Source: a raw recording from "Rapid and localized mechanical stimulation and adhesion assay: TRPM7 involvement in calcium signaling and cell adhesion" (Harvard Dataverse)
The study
The authors vibrate the gel beside single human umbilical vein endothelial cells (HUVECs) with a glass probe and measure intracellular calcium. One series varies the gel coating; the other compares siRNA against the ion channel TRPM7 with non-targeting siRNA.

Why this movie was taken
It is one of many single-field recordings, from the non-targeting siRNA control group (electroporated 2 days earlier). Cells express the ECFP/YPet Cameleon calcium FRET sensor, on fibronectin-coated 20 kPa polyacrylamide at 37 C. Left: DIC. Right: same field, YPet/ECFP ratio (higher = more calcium), log colours: blue <=1.5, cyan 2.0, green 2.7, yellow 3.7, red >=5. Brightness follows sensor fluorescence; colour in dim areas is unreliable. 40x widefield, about 0.4 µm per pixel (inferred). 32 unevenly spaced frames: 1-7 every 30 s (0-180 s), 8-22 every 6-8 s (310-408 s), 23-32 every 30 s (438-708 s). One stimulus (about 207 Hz) falls in the gap between frames 7 and 8; per the paper, the probe was set 6 µm from the cell edge, then lifted. Vibration is not filmed and probe position is not logged. Channels were smoothed, background-subtracted and aligned; no bleach or drift correction.

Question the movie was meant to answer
Does the cell's calcium ratio differ before and after the stimulus and, if so, where and for how long?

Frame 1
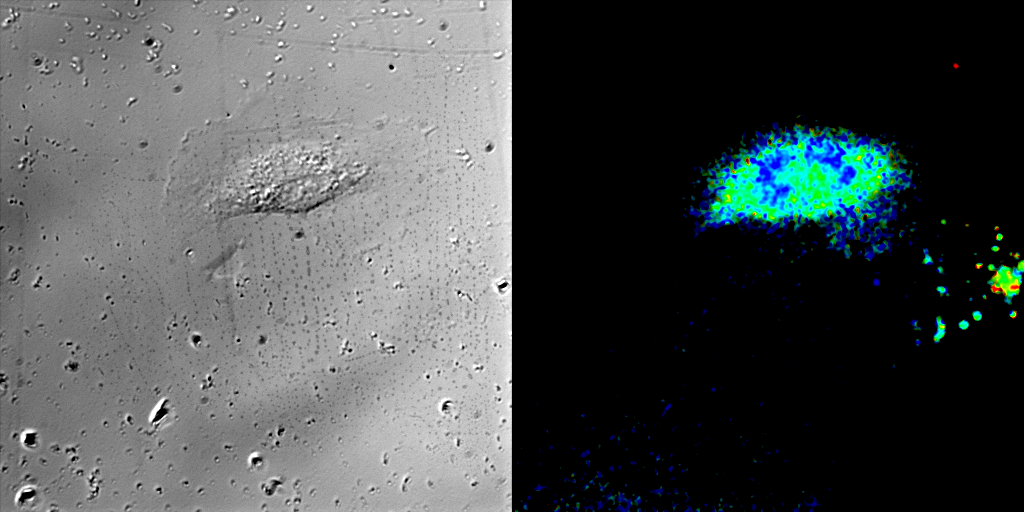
This is a single endothelial cell gripping fibronectin through integrins, which couple the gel to its actin cytoskeleton. Vibrating the gel should therefore pull on its adhesions and membrane. In earlier work on HUVECs on vibrated gels, the calcium response was abolished in most cells by chelating external calcium, and it stayed mostly local when PLC or ER stores were blocked, so entry appears to trigger IP3-driven ER release (PMC3203865). TRPM7, which HUVECs express (PMC3606311), is the candidate entry channel this study tests. Because this cell received non-targeting siRNA, it should keep its TRPM7 and show the normal response. The cytosolic reporter, Cameleon, folds when calcium binds its calmodulin domain, raising the YPet/ECFP ratio.

For now the cell is unstimulated and well spread: DIC shows a thick, granular body with a thin lamella reaching beyond it, so it is anchored to the gel. Its body averages a ratio of about 2.1, consistent with resting calcium, with no obvious wave or hotspot. Patches nearer 1.6 lie over granular cytoplasm beside a smoother oval that is probably the nucleus, so organelles may alter the sensor's reading there. The lamella is too thin to yield a reliable ratio, so scattered high values at the rim are probably noise. High-ratio specks beside the cell match debris, not a responding neighbour. One frame cannot yet show whether this baseline is steady.

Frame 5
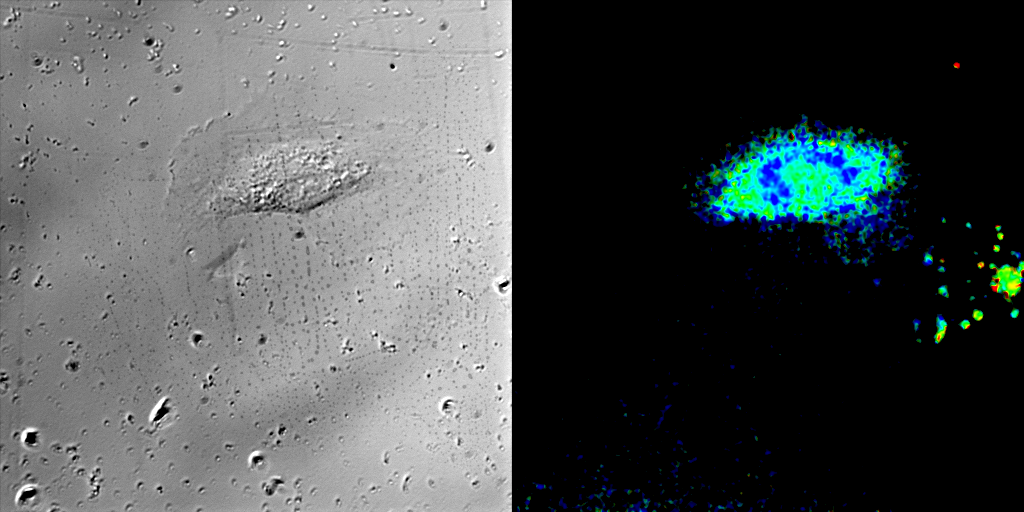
The cell is holding calcium at rest: leak into the cytosol and removal by the ER and plasma-membrane pumps are presumably in balance. Through these five pre-stimulus frames (120 s on the recording schedule) the body's mean ratio only eases from about 2.06 to 2.00, with no wave, no spreading rise and no spontaneous oscillation that this sampling could catch. So small a drift may be bleaching rather than calcium. High specks at the rim last a single frame, so they look like noise in thin cytoplasm rather than local channel openings.

The low patches keep the same places, which favours fixed structure over calcium signals. They partly surround the probable nucleus, so I lean toward perinuclear organelles. These could exclude the sensor or add autofluorescence in the ECFP channel, lowering the ratio.

The body stays spread, while the free margin of the lamella ruffles, so actin is turning over at the edge of an otherwise stable, adherent cell. This steady baseline is what any post-vibration rise must exceed.

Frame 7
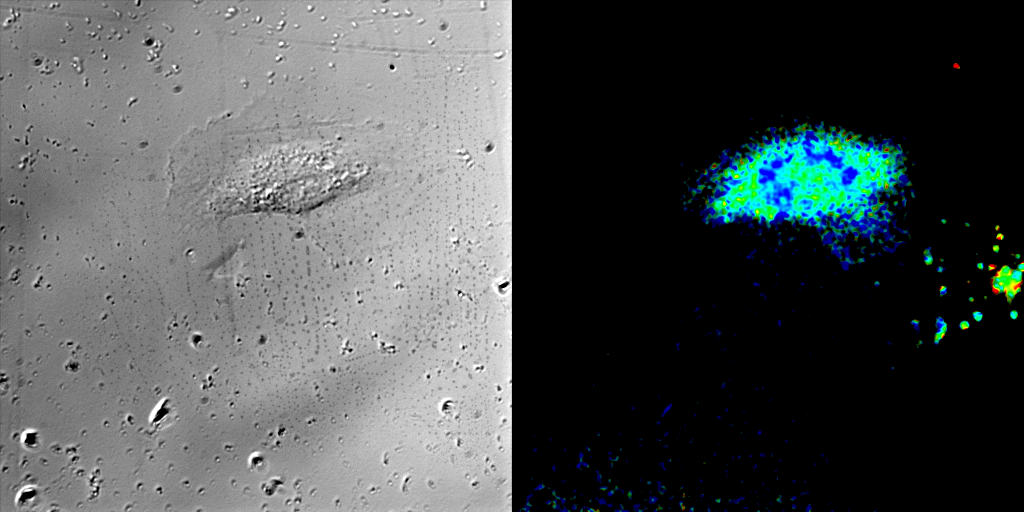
The cell is still at rest, with calcium entry and removal apparently balanced. This is the seventh and last frame before the vibration (180 s on the recording schedule), and the body averages about 2.0, varying by only about 1% between frames, with no wave, spreading rise or sustained hotspot. A small high spot at the cell margin at the sixth frame is gone by the seventh, so it is no larger than the flicker.

The low-ratio patches beside the nucleus seem to merge and break apart, but their pattern is as alike across all seven frames as between neighbouring ones. Their changing edges are therefore pixel noise around fixed structure, which fits perinuclear organelles that barely move in three minutes. A real calcium drop would probably diffuse away rather than persist as discrete patches.

The body outline is steady, so adhesion looks stable. The free margin of the lamella keeps ruffling and has drawn in slightly, by roughly 1 µm since the second frame. Any sustained ratio rise in the next frames would start from a quiet baseline.

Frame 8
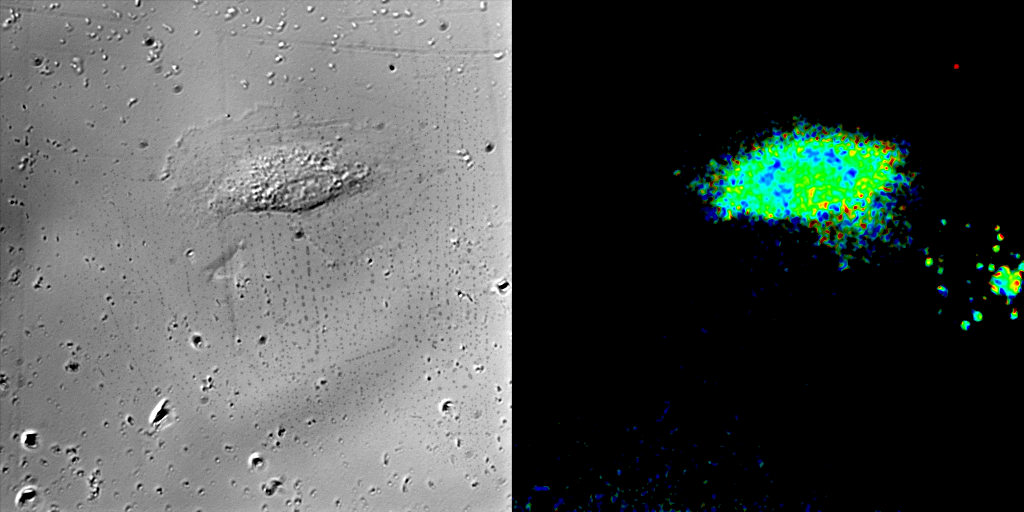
The cell now holds more cytosolic calcium than at rest, so it has probably responded to the vibration. This first post-stimulus frame (310 s on the recording schedule) follows an unfilmed gap of about 130 s. The body's mean ratio has stepped from about 2.02 to 2.37, roughly 17% up and far beyond the 1% flicker before it. The rise is graded along the cell: about 22% at one end and only about 7% at the other.

Loose debris has been swept from a patch of gel just beyond the lamella, roughly 50 to 60 µm across, on the side of the cell that reads highest. The probe was probably set there, so the gradient fits calcium entering on the loaded side and not yet equalised at the far end. Entry through force-sensitive channels, with or without ER release, could cause this, but the movie does not identify the channel, and the onset was missed.

The large debris cluster reads slightly lower than before, and DIC sharpness on the gel is unchanged, which argues against a ratio drift or focus change. The low patches rise in proportion with the rest, so they also report calcium, with a fixed offset that fits organelles.

The body stays spread and attached, but the lamella margin opposite the swept patch lies about 3 µm further in than before the gap: a real retraction, perhaps aided by calcium-driven contractility.

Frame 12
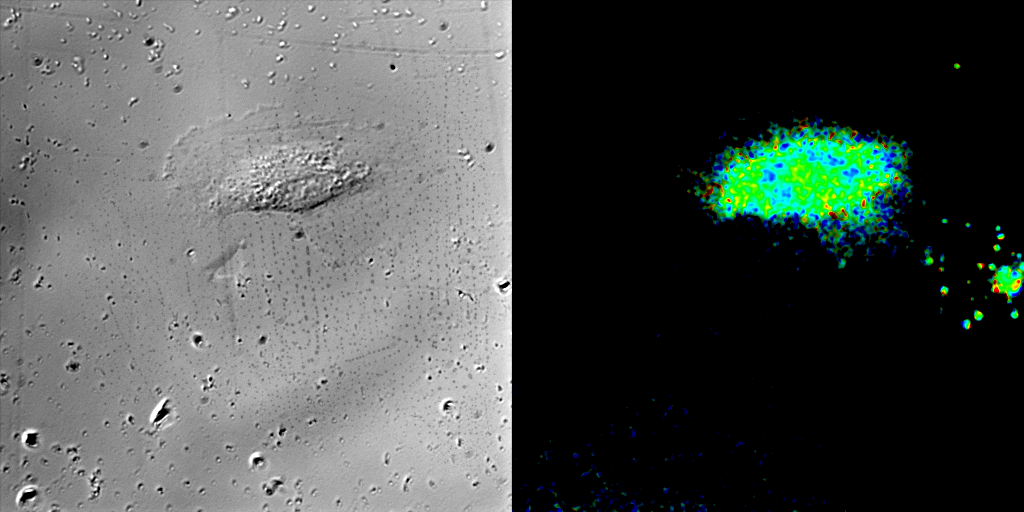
The cell's calcium is still climbing when filming resumes and then holds high, so these frames catch the end of the rise rather than its clearance. The body's mean ratio goes from 2.37 to 2.48 within about 6 s, some 23% above rest, and stays at 2.42 to 2.47 through the current frame (26 s in all on the recording schedule).

The far end of the cell does most of the catching up: it lagged at about 7% above rest in the first frame and reaches about 20% in the second, level with the rest of the body. Calcium therefore appears to have spread from the side facing the probable probe site until the whole cytosol was raised. Diffusion could contribute, and IP3-driven ER release could carry the signal where the gel barely moves, as inferred in earlier vibration experiments (PMC3203865), but this movie cannot separate them. The plateau suggests that continuing entry or release roughly matches pumping.

The debris cluster stays flat, so the rise is not a global drift. The low patches remain in the same perinuclear places and rise with their surroundings. The body remains attached and the lamella margin moves little.

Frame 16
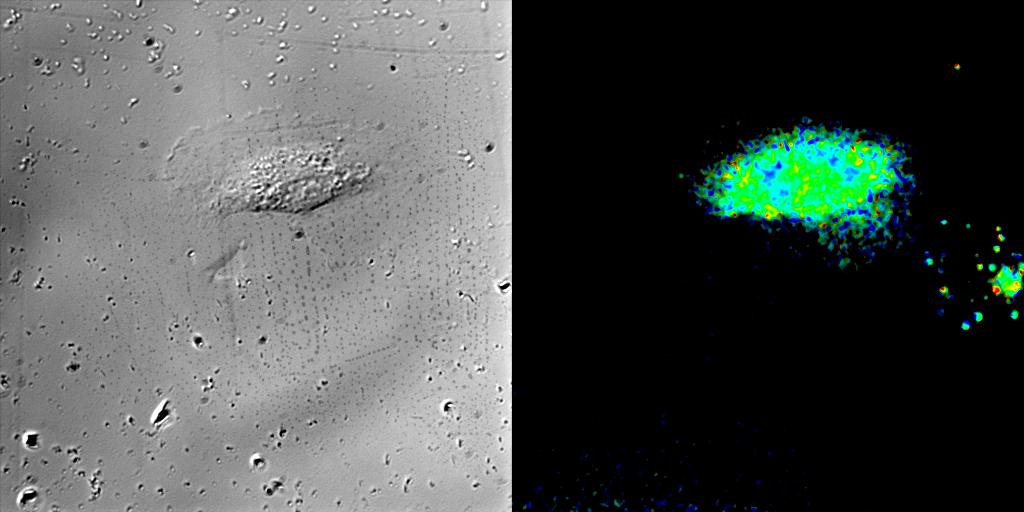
The cell is still holding calcium well above rest and is only beginning to bring it down. Over this interval (30 s on the recording schedule) the body's mean ratio goes from 2.42 through 2.46 to 2.38, still about 18% above the pre-stimulus level at a time when the elevation has been filmed for nearly a minute. Removal by the ER and plasma-membrane pumps is therefore only slightly ahead of continuing entry or release.

The brief higher reading in the second frame is about the size of the frame-to-frame scatter, so I would not call it a second rise. The elevation remains broad, at 16 to 23% along the whole body, with no lasting hotspot, wave or oscillation. The response looks sustained rather than a brief spike.

The low-ratio patches beside the nucleus persist and keep nearly the same fraction, about four fifths, of the surrounding ratio. They look fainter only because the whole cell reads higher, which still fits perinuclear organelles with a fixed offset. The body shows no visible contraction or detachment, while the lamella margin creeps slightly inward.

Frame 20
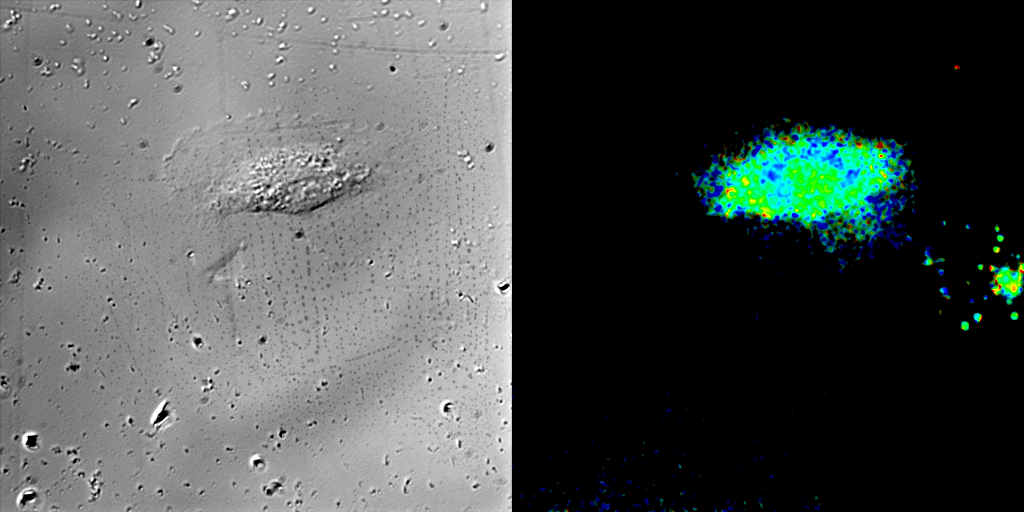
The cell is now clearing its calcium, with pumps in the ER and plasma membrane outpacing whatever entry or release remains. Over these five frames (27 s on the recording schedule) the body's mean ratio falls at every step, from 2.38 to 2.28, taking the elevation from about 18% to 13% above rest. The fall is shared along the body, so it is a whole-cell recovery rather than a local signal. It is much faster than the slow drift seen before the stimulus. Bleaching could add a little under this denser sampling, but the debris cluster shows no matching fall.

The zone over the nucleus falls with the rest and stays about 4 to 5% above its surroundings, close to its small excess before the vibration. I would read that as sensor environment or cell thickness, not as lingering nuclear calcium. The low patches beside it still fit perinuclear organelles. The thin flank facing the swept gel reads lower too, but its signal is too dim to trust.

No wave or second rise appears, and the body stays spread and attached with no sign of damage.

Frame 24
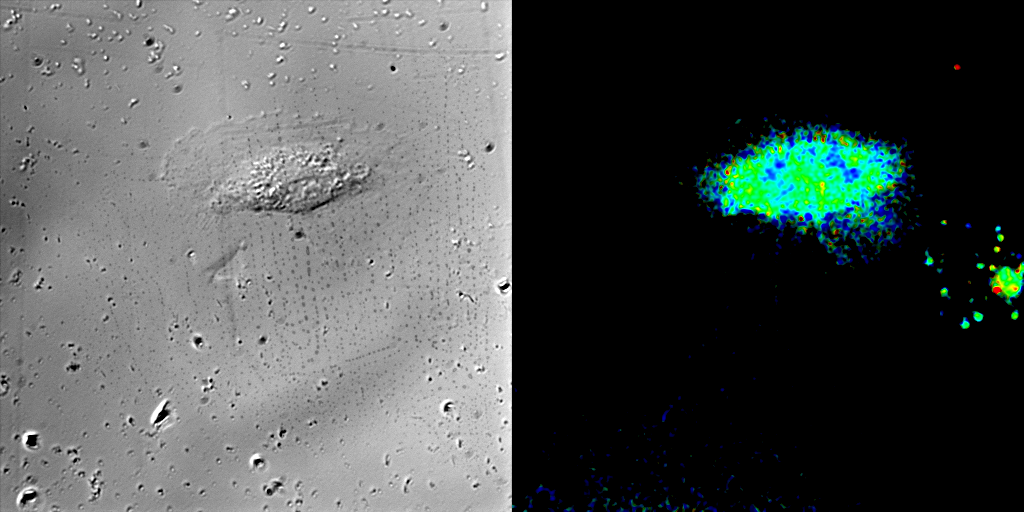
The cell's recovery slows and levels off before it reaches rest. Across these five frames (75 s on the recording schedule, which now slows to 30 s steps) the body's mean ratio eases from 2.28 to 2.24 and then holds at 2.23 to 2.26, about 10 to 12% above the pre-stimulus level. Entry and removal seem to be balancing again, but at a slightly higher set point. Persistent low-level entry or slow store refilling could do this, and so could ECFP bleaching, which would lift the ratio.

The remaining elevation is uneven: the end nearest the swept gel, which rose first, is now only about 5 to 8% up, while the rest of the body stays about 10 to 14% up. Spots near 3.7 come and go without settling anywhere, so none marks lasting channel opening. The nuclear zone keeps its small excess over the surroundings, and the low patches keep their places, fitting fixed perinuclear organelles.

The cell shows no delayed wave or oscillation. The visible response has already outlasted two and a half minutes of filming, and the upper lamella margin continues to draw in slowly while the body stays attached.

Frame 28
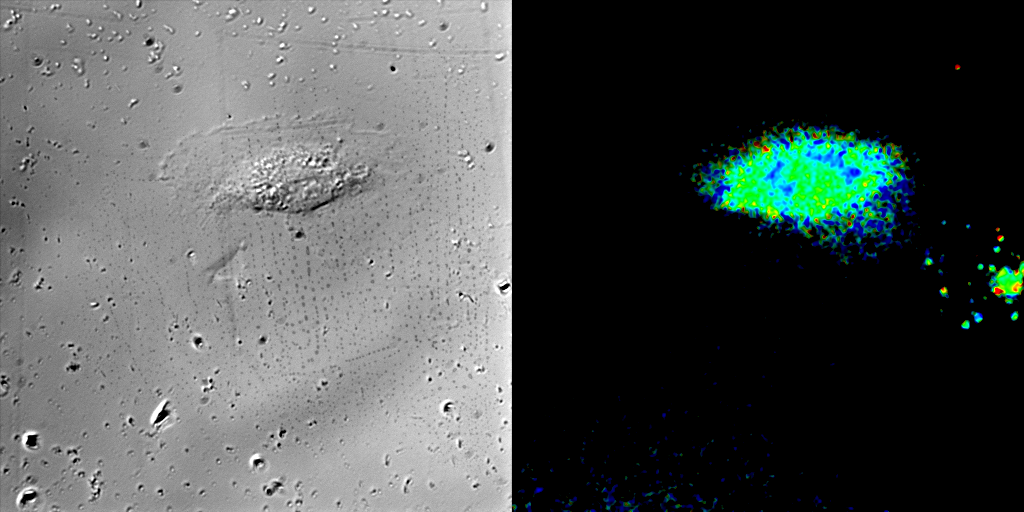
The cell holds a steady, slightly raised ratio, so leak into the cytosol and removal by the pumps appear balanced at a level above the original rest. Over these five frames (120 s on the recording schedule, ending nearly 280 s after the first post-stimulus frame), the body's mean ratio moves between 2.19 and 2.26 without a trend, about 8 to 12% above the pre-stimulus level. High specks at the rim do not last. I see no delayed wave or renewed entry, although a spike lasting a few seconds could fall between 30 s samples.

The low patches still flank the nucleus. Those on one side look clearest at the third frame and then fade, but the overall pattern is as alike across the interval as between neighbouring frames. The changes are mostly noise around fixed structure, as perinuclear organelles would give.

The lamella is not static. Its upper margin withdraws toward the cell body by about 1.5 µm, while the tip at its far end holds or edges outward. The cell is therefore reshaping its lamella, pulling in one margin while the body stays anchored. A thin link between the body and an adhering particle, faint earlier, is now easier to see.

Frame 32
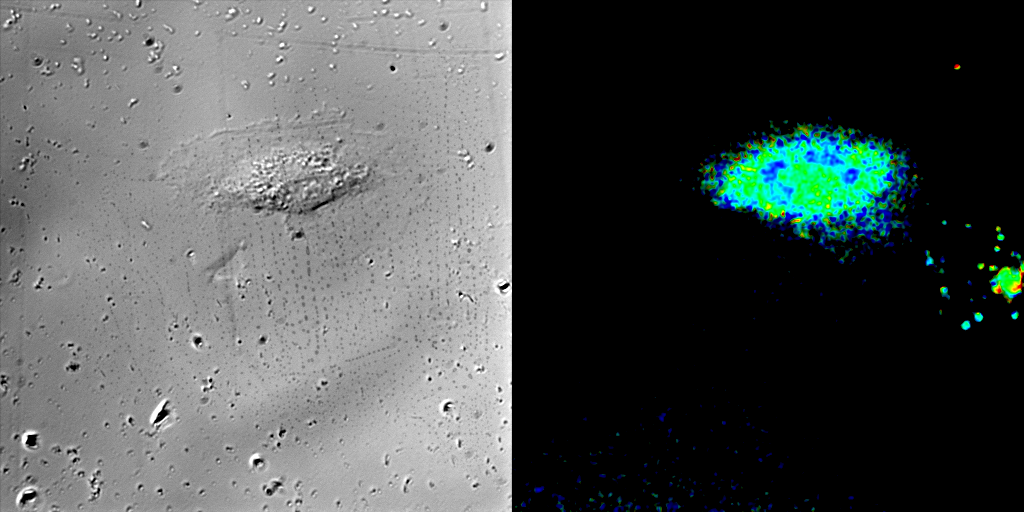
The cell ends the recording with calcium apparently steady and close to rest, though not quite back to it. Over these five frames (120 s on the recording schedule, to 708 s) the body's mean ratio varies from 2.26 to 2.17, ending about 7 to 8% above the pre-stimulus level. The last two frames are the lowest of the recovery, so clearance may still be creeping on; bleaching could also contribute.

The low patches stay in the same places around the nucleus without spreading, which still favours perinuclear organelles over calcium lows. The body remains attached while the upper lamella margin withdraws a further 1 to 2 µm, so the cell is slowly reshaping its edge. A thin link from the body to a nearby particle, present in earlier frames, is now plain; it may be a fibre or membrane strand held at an adhering point.

For the movie's question, the cell shows a whole-body rise of about 23%, higher first on the side facing the probable probe site, held for about half a minute and then falling over the next minute or so to a plateau about 10% above rest. Vibration probably caused it, but the missed onset hides any earlier peak, and this control cell alone cannot show whether TRPM7 was involved.

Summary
The endothelial cell grips fibronectin through integrins tied to its actin, so vibrating the gel should load its adhesions and membrane. In earlier HUVEC vibration work, responses needed external calcium and stretch-activated channels, and spread through the cell by PLC- and ER-dependent release (PMC3203865). Cameleon reports the net result of entry, release and pumping.

Using the recording schedule, the cell was quiet from 0 to 180 s, with a mean body ratio of 2.02 and about 1% flicker. At 310 s, after the unfilmed vibration, it read 2.37, about 22% up at one end and 7% at the other. By 316 s the far end had caught up and the whole body peaked at 2.48, about 23% above rest. It stayed within 2.40 to 2.48 until about 358 s, then fell with a time constant of roughly a minute to about 2.2, where it held from about 408 s. At 708 s it was 2.17, still 7 to 8% above rest. I saw no second wave or oscillation, and the body stayed attached while one lamella margin retracted.

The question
Yes, the ratio differs after the stimulus. The rise covers the whole body, so it is global. It starts higher on the side facing a patch of gel that was swept clear of debris during the gap, probably where the probe was placed, and reaches the opposite end about 6 s later. It stays near its peak for about 50 s of filming, is about 13% up at 393 s, and levels off about 10% above rest without full return.

A focus change or global drift is unlikely: DIC sharpness on the gel is constant, and the largest debris cluster shifts slightly the other way. The small residual is less certain, since bleaching is uncorrected. Two other non-targeting cells also rose, by about 13% and 24%; one TRPM7 siRNA cell rose about 8%. Those few cells cannot test TRPM7's role, and the 130 s gap hides the onset and any earlier peak.

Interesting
The first two post-stimulus frames seem to catch calcium spreading along the cell. Entry at the loaded side followed by diffusion or ER release would explain it. I am fairly confident of the lag, less so of the cause, because the probe site is inferred. Filming through the stimulus, with and without ER depletion, would test it.

The low-ratio patches beside the nucleus stay at about four fifths of their surroundings throughout, rising and falling with the cell. They look shallower at the peak only because everything reads higher. Organelles adding ECFP-channel autofluorescence or excluding sensor would do this; separate ECFP and YPet images and unlabelled cells would tell.

The upper lamella margin drew in about 1 µm before the stimulus, about 3 µm across the gap and about 5 µm more by 708 s, while its far tip edged outward. The retraction is real, but it began before the vibration, so calcium-driven contraction is only a guess. Sham controls with actin or myosin imaging would test it.

